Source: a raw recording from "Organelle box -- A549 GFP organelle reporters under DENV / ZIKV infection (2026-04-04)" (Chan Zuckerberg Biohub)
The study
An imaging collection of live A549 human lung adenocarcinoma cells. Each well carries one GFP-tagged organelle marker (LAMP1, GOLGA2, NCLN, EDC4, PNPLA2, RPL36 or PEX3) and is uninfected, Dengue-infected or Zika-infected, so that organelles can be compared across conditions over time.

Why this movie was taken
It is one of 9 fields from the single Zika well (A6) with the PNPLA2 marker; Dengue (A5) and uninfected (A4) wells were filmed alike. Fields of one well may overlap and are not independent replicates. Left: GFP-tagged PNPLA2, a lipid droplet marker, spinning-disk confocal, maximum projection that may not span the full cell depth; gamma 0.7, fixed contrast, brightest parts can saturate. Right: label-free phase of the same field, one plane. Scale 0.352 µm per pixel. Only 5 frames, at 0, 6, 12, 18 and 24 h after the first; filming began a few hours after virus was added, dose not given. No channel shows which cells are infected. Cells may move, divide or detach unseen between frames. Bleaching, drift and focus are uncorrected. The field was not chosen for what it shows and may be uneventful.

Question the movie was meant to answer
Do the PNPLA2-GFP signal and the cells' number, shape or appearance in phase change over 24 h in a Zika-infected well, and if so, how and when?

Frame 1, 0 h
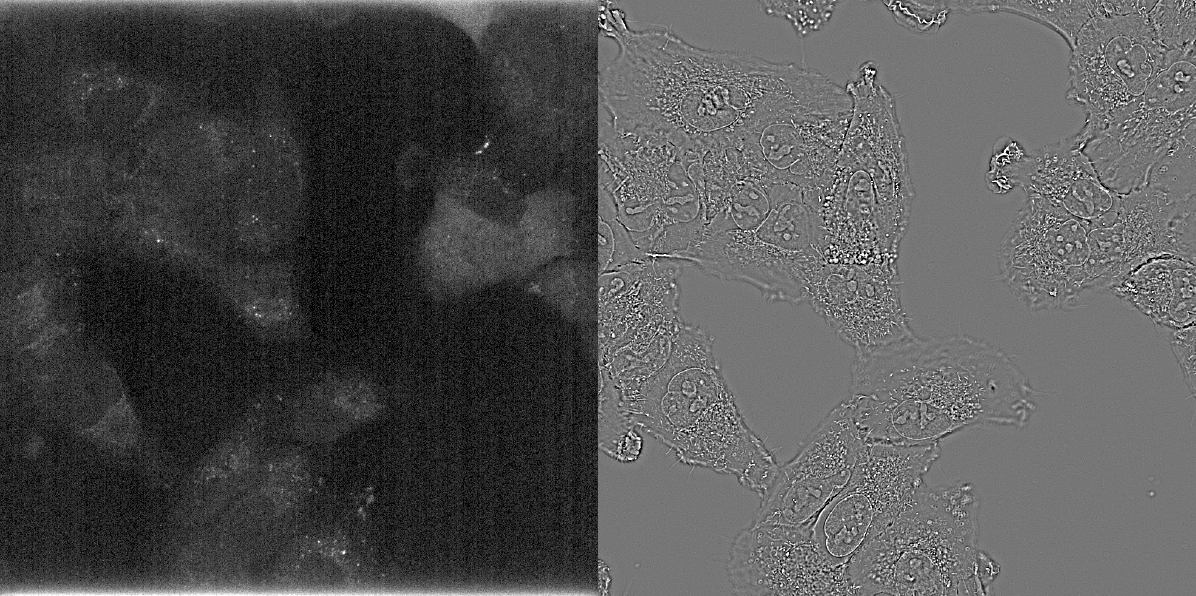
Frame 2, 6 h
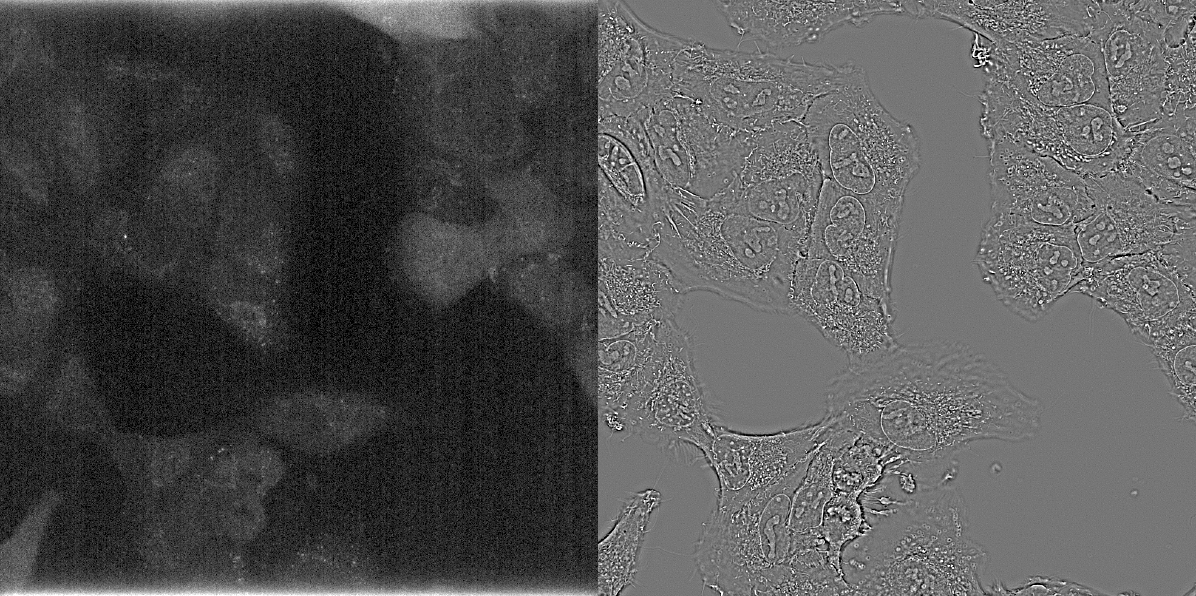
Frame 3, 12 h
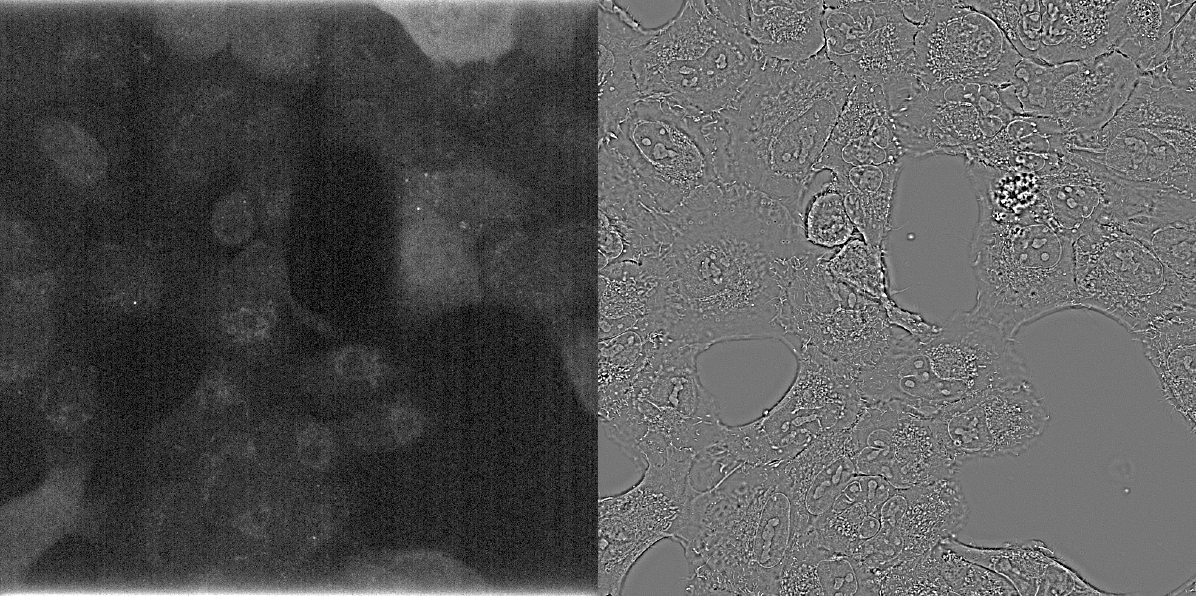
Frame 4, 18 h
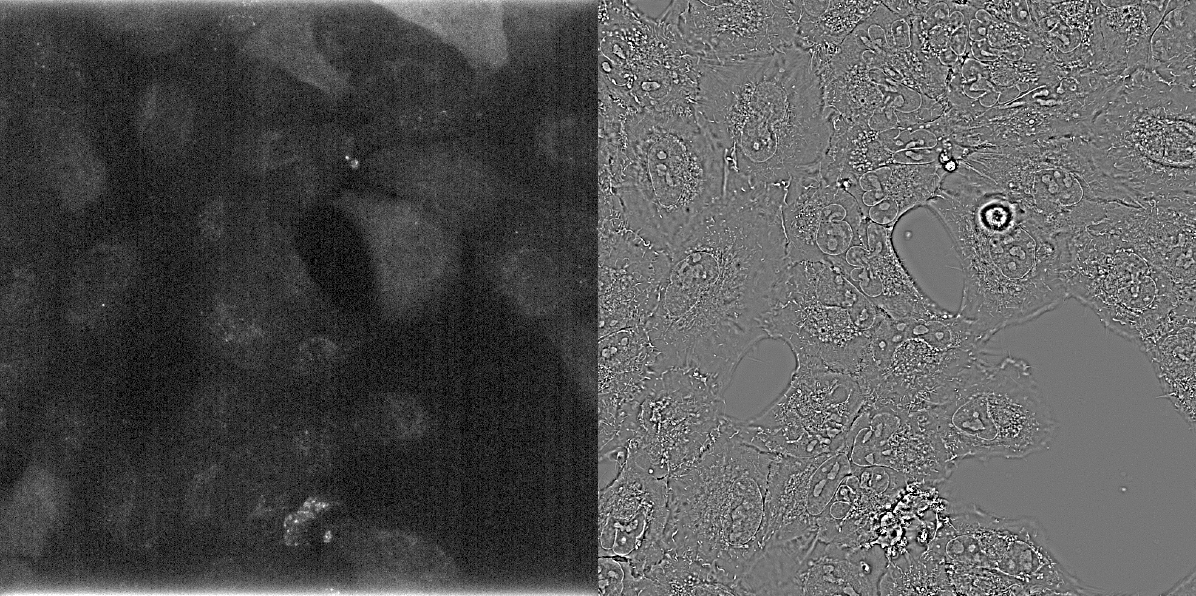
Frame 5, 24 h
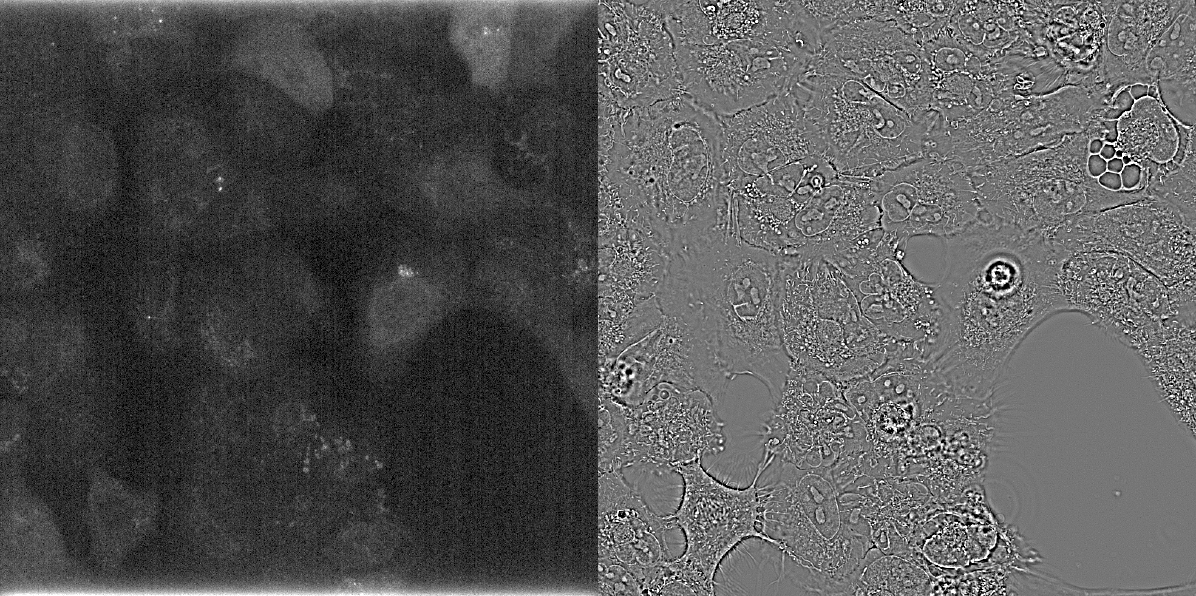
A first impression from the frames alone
One cell fills with large clear vacuoles that exclude PNPLA2-GFP, within one 6 h interval. Frames: at 24 h a cell holds a foam of tightly packed, clear, smooth-walled vacuoles around a granular, round-edged centre; no such cell is visible at 18 h. The GFP panel shows a dark zone there, with weak branched strands along its inner side and no bright rims around the vacuoles. Established: Zika causes ER-derived vacuolation and paraptosis-like death in other cells, whereas droplets carrying the lipase would be expected to show rims. Inference: swollen ER or endolysosomes are more likely than giant droplets, and the strands may be compressed cytoplasm or ER still holding the lipase. The abrupt change in one cell among flat neighbours suggests a threshold event. Earlier comparison notes report vacuolated cells in two other Zika fields at 24 h and none in three uninfected fields, all from one well per condition.

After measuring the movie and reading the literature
Clear foam beside one cell, Zika well
In a Zika-treated well, one lung cell was bordered at the last time point by a foam of clear, apparently watery compartments, and looser clear compartments appeared in both other Zika fields checked, but whether they lie inside or between cells, and whether the virus caused them, is untested.

Untested first. Nothing here shows which cells are infected, what membrane bounds the compartments, or whether they lie inside or between cells. No ER, endolysosome or plasma-membrane marker, tracer, z-stack or intermediate frame is available, so ER origin, viral cause and a "threshold event" remain inference.

What is seen. At 24 h one cell near the upper right of this Zika field is bordered by a foam of clear, smooth, closely packed compartments around a granular, sharp-edged body. Four measurable compartments are 5-7 µm across. GFP in two large ones equals the cell-free gap in the same columns (19.3 and 18.5 against 18.9), while the body reads 28 and a strand between foam and body 38. Against a simple void, the upper compartments read 25, and a flat cell-covered region at 18 h reads only 19. Phase inside two large compartments is near medium (131-133 against 118). Oil droplets are therefore unlikely, though missing rims prove little with a weak reporter. No foam is visible at 18 h. A granular, dark-rimmed cell lay nearby then, but I could not show it is the same cell.

Does it repeat? Dense foam: one cell in one of three Zika fields. Looser clear compartments: both other Zika fields at 24 h, as angular moats around about three cells in ZIKV_4 and small round vacuoles around at least one cell in ZIKV_1. Two uninfected fields and one Dengue field show no foam, but one uninfected field has a similar single gap, and one Dengue cell has small dark perinuclear blobs. The detector setting tuned on the foam gave 4, 2 and 1 hits in Zika at 24 h, none in ten uninfected frames, and one in Dengue at 0 h. With one well per condition this is a lead only.

What it may mean. I favour fluid-filled vacuoles in the outer cytoplasm (about 50%), over fluid trapped between a contracting cell and its neighbours (about 38%). The moats and an uninfected cell's septum-like comb fit the rival; the closed multi-layer foam fits vacuoles. Projection tends to fill voids, so it would not create the dark zone; high-pass phase in one plane can exaggerate walls or make open spaces look closed.

Literature. The dataset has no paper. Nearest opened is Zika vacuolation with paraptosis-like death in myoblasts, with neural progenitors and a review; the primary paper could not be opened. A549 passages read describe rounding, shrinkage and blebbing. What is left as new is at most another cell type for a known effect.

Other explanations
1. Fluid between a contracting cell and its neighbours, divided by retraction strands or membrane sheets (about 38%). FOR: ZIKV_4 has angular clear moats around intact bodies, with GFP 18.2-20.2 in the moats and 15.5-22.1 in cell-free ground (in the left moat's own columns it is higher, 20.2 against 15.5); uninfected U5 has one smooth clear gap that looks alike; uninfected U2 has a cell with a comb of short septa like the right edge here; ZIKV_1 has dark slits at cell junctions at 18 h. AGAINST: strands do not readily make a closed, multi-layer foam of rounded polygons. May explain the ZIKV_4 moats better than the main foam.
2. ER versus endolysosome, macropinosome or autophagic vacuole: sub-cases of the leading explanation, not separable here.
3. Late blebbing or oncotic swelling of a dying cell (about 8%). FOR: other granular, dying bodies in the field. AGAINST: foam embedded between flat neighbours, sharp intact body.
4. Giant lipid droplets (about 3%). AGAINST: no rims, GFP at background, phase near medium.
5. Imaging artefact (about 1%). Both panels agree and the rest of the frame is sharp. The high-pass phase reconstruction sharpens walls and a single plane can make open spaces look closed, but neither would create foam at one place only. A maximum projection tends to fill voids, so it would not create a dark zone, though it may not span the cell.

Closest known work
Nearest opened: PMC7508361 (by passages): strong vacuolation with caspase-independent, paraptosis-like death in Zika-infected human myoblasts. Same: vacuoles under Zika. Differs: cell type, infection shown, EM.
PMC9555206 (by passages): vacuoles by EM in infected neural progenitors; also summarises Monel et al.
PMC6971992 (by passages): review of the same effect.
Monel et al. 2017 EMBO J (PMC5470047): tried, not in the open collection. Known only through papers citing it: massive ER-derived vacuolation in Zika-infected HeLa, foreskin fibroblasts and astrocytes. Its own text on A549, if any, was not read.
PMC9431523 (by passages): Zika-infected A549 at MOI 1, impedance falls from about 24 h with cell rounding; no vacuoles in the passages read.
PMC7349056 (by passages): Zika-infected A549 show shrinkage and membrane blebbing, called apoptotic; no vacuolation in the passages read.
PMC9267113 (abstract only): drug-induced vacuolation in A549, so these cells can vacuolate without virus.
Left as new: at most the appearance in live A549 by label-free phase with a dim lipase reporter, unproven as infection.

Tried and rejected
Two basin or threshold detectors failed their positive control: they found only 0-2 of the foam vacuoles because walls leak and interiors are domed, so their near-zero counts elsewhere mean nothing. Two settings of the third detector missed or merged the foam; only threshold 140 with removal of objects under 40 px found four foam vacuoles. It was chosen because it found the known case, so its counts are exploratory. It also missed large moats seen by eye in ZIKV_4 and the uninfected gap in a check, and hit one Dengue frame at 0 h that I did not inspect closely. Frame registration to trace the predecessor failed. A Dengue cell with small dark blobs around its nucleus at 24 h was inspected and not counted, being far smaller and not foam; it could be a milder vacuolated cell, which would weaken any Zika-only reading. The 6 h frames of the other movies were covered by the detector but not viewed by eye. Counting was not blind. A sixth movie could not be opened (limit).

